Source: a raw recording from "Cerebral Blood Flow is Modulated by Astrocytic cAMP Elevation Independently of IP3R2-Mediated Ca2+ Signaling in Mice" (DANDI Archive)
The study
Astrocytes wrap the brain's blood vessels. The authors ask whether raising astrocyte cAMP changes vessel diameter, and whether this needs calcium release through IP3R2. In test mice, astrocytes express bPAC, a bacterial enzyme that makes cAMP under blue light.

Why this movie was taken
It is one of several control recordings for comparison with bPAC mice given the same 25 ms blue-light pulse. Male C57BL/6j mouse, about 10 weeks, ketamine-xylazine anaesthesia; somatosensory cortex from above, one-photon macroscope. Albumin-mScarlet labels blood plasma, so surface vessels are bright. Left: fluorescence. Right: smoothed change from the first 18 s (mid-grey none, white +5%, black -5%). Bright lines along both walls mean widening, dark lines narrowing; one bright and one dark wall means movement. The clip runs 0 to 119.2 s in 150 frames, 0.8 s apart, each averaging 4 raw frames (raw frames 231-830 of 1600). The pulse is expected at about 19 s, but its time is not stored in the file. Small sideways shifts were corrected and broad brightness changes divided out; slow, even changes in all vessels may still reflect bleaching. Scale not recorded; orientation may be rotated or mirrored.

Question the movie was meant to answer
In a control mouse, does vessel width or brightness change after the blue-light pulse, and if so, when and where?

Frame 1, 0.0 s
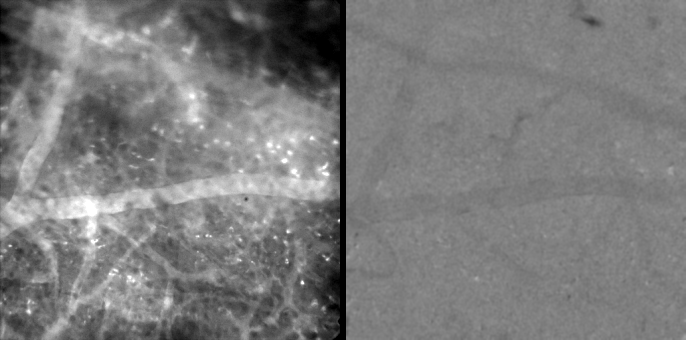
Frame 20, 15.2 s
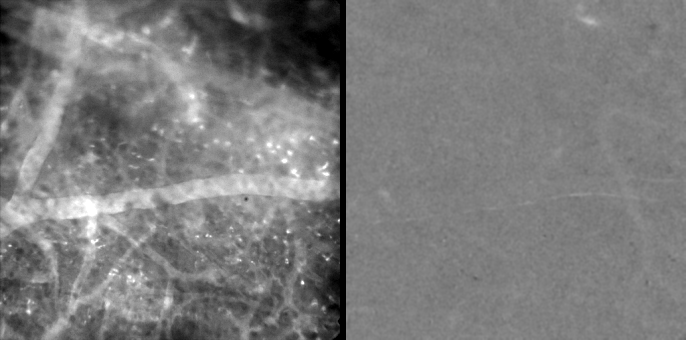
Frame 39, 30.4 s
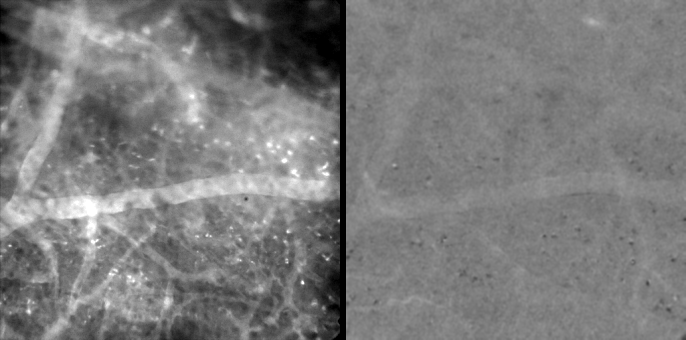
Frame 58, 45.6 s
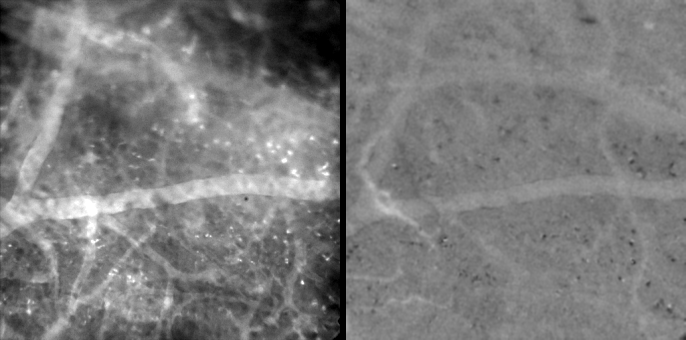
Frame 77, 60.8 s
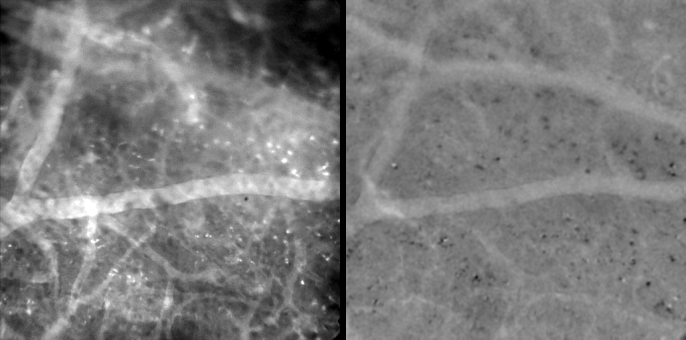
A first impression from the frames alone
Signal from the far-end branch seems to hook into one side of the arch, as an unmixed stream would. Seen in the close-up: at 15.2, 20.0 and 45.6-47.2 s the bright far-end branch bends where it meets the arch and continues along the near side of the arch toward the field edge. At 23.2 and 54.4 s a different, narrower lane of the arch is bright, in line with the straight continuation. Inference: two inputs with different plasma content may run side by side below a converging junction, which would make the arch a vein flowing toward that edge. This adds a second lane, matched to its own tributary, to the lane already noted. A diverging branch skimming from the near-wall layer, with flow the other way, would look the same in still frames.

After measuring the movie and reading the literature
Blood from joining veins seems to keep lanes
Where small vessels meet a larger one on the mouse brain surface, the faint flicker of each one's plasma label continues in its own side-by-side lane of the larger vessel, as expected if joining streams of blood have not yet mixed.

Veins collect blood from many tributaries, and at low speed and small size joining streams need not mix at once. The first reader suspected this from a hook in a few still frames.

The hook is real in frames 20, 26, 59 and 61, with a central lane instead in 28-30 and 68-69. Quoted frames 58 and 60 are weak. The stronger evidence is the whole recording: the branch follows only the near lane beyond its junction (r=0.54 falling to 0.35), the straight continuation follows the centre (0.81-0.88), and the two are unrelated (0.00). With the lane position chosen in one half and tested in the other, the branch gives 0.41 and 0.56, and about -0.2 on the other side of the junction. Three of five inputs have firm lanes at the far side; two pass only after the others are removed. Lane order follows the order and side of joining.

Direction is less secure. The stem leads the arch in three of four stretches, the fourth having p=0.08. But the branch's own lag is not significant, and two other inputs lean the opposite way without significance. Frames 0.8 s apart are coarse. Rightward flow, and hence an inflowing branch, is the better reading rather than proven.

Lanes are clear at one junction each in 975 and 988, modest in 971, unresolved in 987 and absent for the seeds used in 977. In 975 and 988 inputs lead the shared vessel in six of six tests, one differing between halves. Junctions were picked by eye.

Could processing create it? Averaging four raw frames blurs timing and can hide lags, but cannot sort inputs into lanes. Shift correction could make paired edges, seen on the trunk, not a filled lane matched to one input. Brightness division can add negative halos and may explain the stem/top-branch correlation of -0.59. Wide-field projection is the real limit: vessels at different depths overlap, and the upper branch may run beside the arch before entering. The left panel agrees but shares these corrections. The excerpt includes frames before the pulse, where the match already holds (0.42), so it is not a light response.

Vein identity, pial or dural position and the source of the flicker are untested. The source paper was unavailable; the record mentions no streams. Lack of mixing after converging microchannels is known (PMC6941945), and layered venous flow in the retina is textbook knowledge. What may be new is reading it from spontaneous plasma-label flicker in mouse surface vessels.

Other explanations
1. Diverging branch skimming one layer, flow the other way: gives the same static map. Against: stem leads the arch (3 of 4 stretches). For: top- and upper-branch lags have the opposite sign, not significant. It would also need several independent streams already present upstream. About 9%.
2. Separate vessels side by side or stacked: not testable here, since there is no depth scan and the arch is blurred. For: upper branch at -13 px has its own bump in the mean profile before closing to -8. Against: five such vessels in joining order, stem lane displaced 4 px, lanes at junctions in two other animals. About 11%.
3. Processing, motion, glow or display: under 2% for the lanes. Trunk, outside strip, wrong-side strip and circular-shift nulls are negative. See full report for processing steps.
4. Blue-light response: rejected as the cause; present before the pulse, r=0.42.
5. Borders between streams shift with flow ratio rather than content changing: not separated; still requires unmixed streams.

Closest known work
Nearest opened: PMC6941945 (passages). In microchannels, a two-peaked red-cell profile after converging branches is attributed to probable lack of mixing. Same principle; differs in being in vitro, 10 um channels, direct cell counting. Left as new: seeing lanes tied to their own inputs in living mouse surface vessels from spontaneous flicker of a plasma label.
Others: PMC4735796 (opened, passages): 2D simulation, cell-free region at the tip of a confluence. PMC4605724 (opened, passages): venular speckle imaging, branching disrupts the cell-free layer; no lanes. PMC9606131 (opened by keyword): the plasma label; passages returned report no such flicker. PMC10487464 (opened, passages): same kind of preparation, diameter only. PMC10944460 (opened, passages): its parallel venous streams are separate vessels. PMC7142492 (not opened, abstract): co-flowing blood streams in a device. Established knowledge, not retrieved in searches: layered filling of retinal veins in fluorescein angiography.

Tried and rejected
Single-frame proof: rejected, frames 58 and 60 do not clearly follow the branch. Branch lag as proof of direction: not significant. Upper-branch lag: positive within the branch (0.24) but about zero or negative into the arch. Stem lag does not keep growing with distance (0.28 at x=185, 0.21 at the edge), and in 975 lane A falls from 0.40 to 0.23, so no speed can be given. Left-branch own lag positive but not significant. First left-branch seed missed the vessel, replaced. 977 seeds failed and were not re-chosen. No lane broadening found: FWHM stayed 8-13 px, so loss of amplitude cannot be assigned to mixing. A check failed on an import.

